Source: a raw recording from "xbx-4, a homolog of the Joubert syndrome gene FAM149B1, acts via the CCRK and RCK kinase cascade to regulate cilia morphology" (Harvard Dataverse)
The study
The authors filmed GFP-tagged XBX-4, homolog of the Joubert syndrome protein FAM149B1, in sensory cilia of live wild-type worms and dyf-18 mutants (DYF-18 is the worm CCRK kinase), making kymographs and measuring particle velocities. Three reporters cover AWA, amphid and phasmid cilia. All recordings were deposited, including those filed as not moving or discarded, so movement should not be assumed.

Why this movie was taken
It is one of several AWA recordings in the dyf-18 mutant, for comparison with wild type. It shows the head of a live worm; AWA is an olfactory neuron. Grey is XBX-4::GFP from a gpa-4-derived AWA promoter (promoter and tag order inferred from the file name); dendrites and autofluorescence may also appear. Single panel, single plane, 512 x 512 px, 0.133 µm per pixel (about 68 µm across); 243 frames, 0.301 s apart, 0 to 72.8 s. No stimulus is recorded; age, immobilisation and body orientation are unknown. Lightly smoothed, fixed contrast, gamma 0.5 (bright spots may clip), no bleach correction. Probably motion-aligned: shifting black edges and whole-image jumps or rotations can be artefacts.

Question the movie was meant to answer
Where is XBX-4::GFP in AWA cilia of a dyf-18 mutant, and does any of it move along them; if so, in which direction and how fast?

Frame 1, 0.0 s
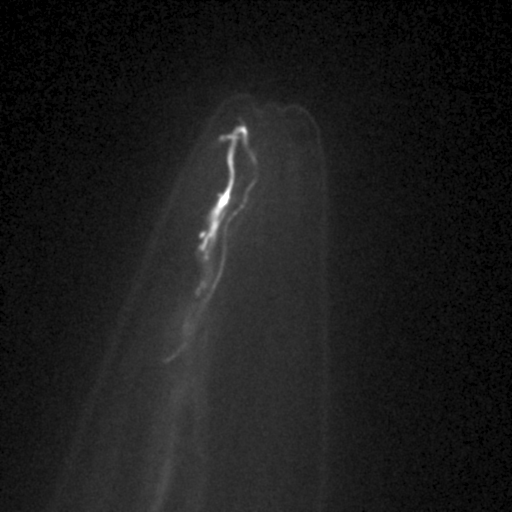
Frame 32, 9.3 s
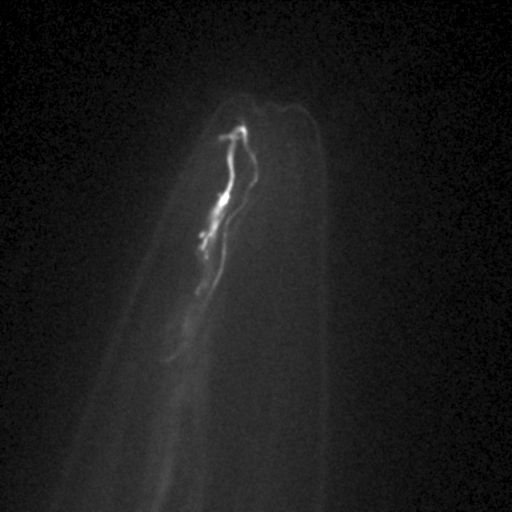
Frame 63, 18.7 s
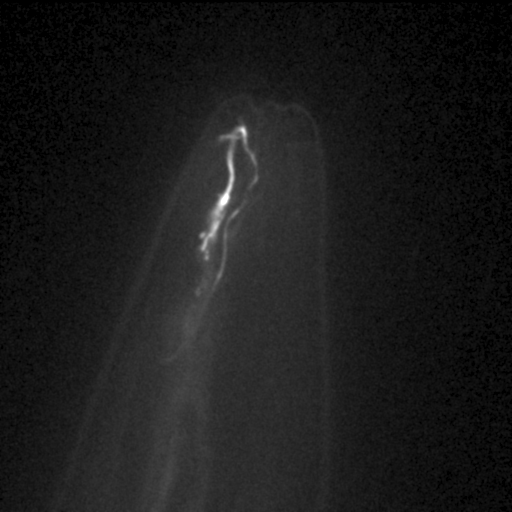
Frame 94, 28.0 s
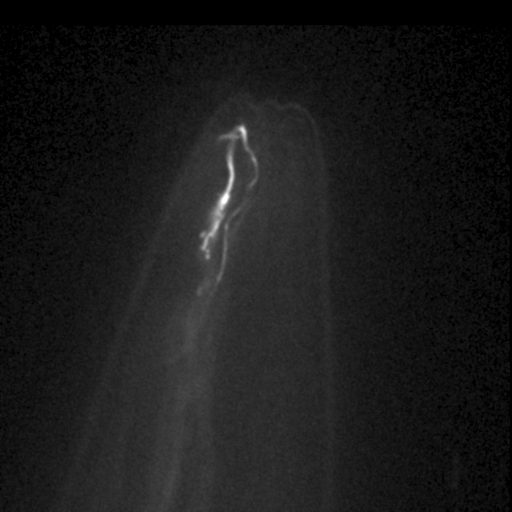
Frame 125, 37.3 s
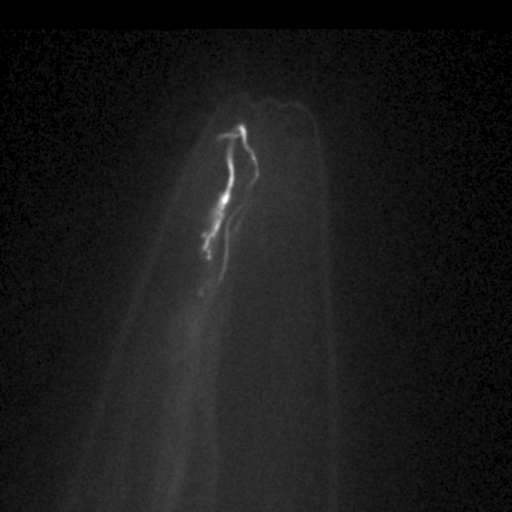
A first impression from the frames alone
Trains more than double their speed along one cilium, after an unusually long slow zone. XBX-4::GFP particles move at about 0.5 µm/s in the trunk and for about 8 µm past the hook, about 0.7 µm/s in the oblique stretch, and 1.1–1.3 µm/s in the rear strand. The same bright trains accelerate (about 3–14 s and 12–29 s), and later trains repeat the step in the same place. In other worm cilia these values match kinesin-II alone and OSM-3 alone (PMC3112216). If the trunk begins at the base, the slow zone spans well over 10 µm, far more than the few micrometres of a typical amphid middle segment. Loss of DYF-18 might therefore let kinesin-II keep trains further out, or delay OSM-3 engagement, without blocking the final handover. AWA might also normally have a long slow zone, and tilt in depth contributes to apparent speed.

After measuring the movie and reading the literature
Transport trains speed up midway along mutant cilium
In smell-neuron cilia of worms lacking the kinase DYF-18, protein trains sped up on their way outward in three of four movies (26 of 27 measured trains); in one worm the slow stretch ran about 14 micrometres from the apparent base, but whether the mutation causes this is untested.

First, what could not be tested. No motor was imaged, there is no depth information, and neither of two wild-type movies gave trackable trains. The cause of what follows, including any role of DYF-18, is therefore inferred.

Cilia are built by trains carrying protein outward. In worm sensory cilia slow kinesin-II is gradually replaced by faster OSM-3 (PMC11043347). This movie shows XBX-4::GFP in the AWA cilium of a dyf-18 mutant, a long strand that runs to the nose, hooks and returns tailward.

The first reader's observation holds. Along the traced path, outward trains move at 0.42-0.55 µm/s up to about 23 µm, at 0.75-0.95 at 28-30 µm, and at 1.1-1.3 beyond 31 µm. Of 17 seeded trains, 8 could be measured on both sides; 8 of 8 were faster distally (medians 0.49 and 1.11 µm/s). In a uniform slow stretch the same tracker called 4 of 11 trains faster. The change is a ramp over 8-10 µm rather than a step. Counted from the bright bulb, taken as the base, the slow part spans about 14-16 µm, with a gap around the hook where speed is poorly measured.

Acceleration recurs in 2 of 3 other dyf-18 movies: 7 of 7 paired trains in 004 (median ratio about 1.75) and 11 of 12 in 016 (about 1.4; one train slowed). Movie 021 shows only a fast stretch. A slow zone measured from a visible base was obtained in the main movie alone.

Projection cannot make the whole effect in the main movie: it would need tilts above 60 degrees over many micrometres of a strand that stays thin. It probably shapes the ramp, because the head rotates, and it could explain much of the weaker rise in 016.

The motor reading is only partly supported. Speeds match single motors in the main movie, but in 004 and 016 the slow speeds, about 0.7-0.85 µm/s, fit the ordinary two-motor rate equally well, and fast speeds in 004 and 021 exceed 1.2 µm/s. A gradual motor handover remains the best explanation, about 60%.

The nearest known result is the gradual handover in wild-type phasmid cilia (PMC11043347). What remains new is its occurrence in dyf-18 AWA cilia and, in one worm, its distance from the base. Since dyf-18 loss is known to elongate cilia, and the middle segment in ADL (cited in PMC9391949), this is a natural extension. The source paper was not readable; its deposit includes kymographs and velocities, so the authors may have noticed.

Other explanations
1. Tilt in depth. FOR: single-plane projection; the apparent speed at 28-30 µm changes while the head rotates, so tilt probably shapes the ramp. AGAINST as sole cause in 008: hiding 1.2 as 0.45-0.5 needs 64-68 degrees, i.e. about 30 µm of depth over about 14 µm of projected path, more than the head width (roughly 20 µm by eye), with widths staying narrow. Sole cause in 008 about 5%; in 016, where the median rise is only about 1.4-fold (46 degrees), tilt is not excluded.
2. The whole cilium is simply longer, or wild-type AWA behaves the same. FOR: dyf-18 loss elongates cilia (PMC9391949); wild type untestable. About 40-45%; compatible with a motor handover.
3. Altered axoneme or crowding slows the same motors. FOR: these kinases also affect axonemal microtubules. No discriminating data. About 25%.
4. Strand mix-up or tracker bias. AGAINST: bright trains are continuous through the ramp, and 8/8 against 4/11 in the flat control. Under 5% in 008; higher for 016 upstream of the out-of-focus gap at 8-14 µm.
5. Wrong frame interval. Scales all speeds in a movie and cannot make a ramp; could explain the high values in 004.

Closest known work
NEAREST OPENED: PMC11043347 (passages). Same: trains accelerate gradually as OSM-3 replaces kinesin-II. Differs: wild-type phasmid cilia, handover zone just past the transition zone (about 1 µm). Left as new: the acceleration in dyf-18 AWA cilia (3 movies), and in one of them its onset about 14-16 µm from the apparent base.
PMC3112216 (opened at passages): middle 0.75-0.79 and distal 1.19-1.25 µm/s; cites about 0.5 and 1.2 for single motors. Same: two-speed cilia. Differs: reporter, neurons, genotype.
PMC9391949 (opened): dyf-18 loss elongates cilia; cites Park 2021 for longer ADL middle segments in dyf-18; AWA cilia lack clearly demarcated segments. Differs: no transport speeds.
PMC11593760 (opened at passages): AWA IFT measured only in the proximal stalk; S2 Table not seen.
PMC11217292 (opened at passages): motor handover summarised; dyf-5 mutations suppress hyperactive OSM-3. No dyf-18 AWA speeds in the passages read.
PMC5846859 (opened at passages): no relevant passage on dyf-18 speed returned.
Recalled, not opened: Burghoorn 2007 and Yi 2018 (DYF-5/DYF-18 and kinesin-2 motility). If as recalled, the proposed mechanism is already in print for other cilia.

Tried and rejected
Wild type: four traces in wt085 (stalk, branches, tips) and one in wt089 gave shear energies 0.12-0.31 with similar scores in both directions and no tracks. The method finds trains in mutants, but wild-type branches are short, dim or out of focus: untestable, not absent.
Intensity times speed as a constant-flux check: failed, the product varied several-fold with focus and across the hook.
d016 at 8-14 µm and the first trace in d021 (trunk): no readable trains. One 016 train slowed (ratio 0.78) and two barely changed (1.04, 1.05).
Projection, averaging, excerpting: tilt is discussed under rivals. In 004 each frame is a mean of 3 raw frames, which blurs but does not bend tracks. Rigid alignment errors move the whole image at once and cannot give speed that depends on position; 004 has a jump near 43 s, so it was tracked in two parts. My temporal high-pass weakens slow or static signal but does not change slopes. Positions refer to one path traced on the first 90 frames; the late path drifts slightly from it.
Retrograde: a few fast streaks seen, no consistent speed. A check crashed and was repeated as a check.

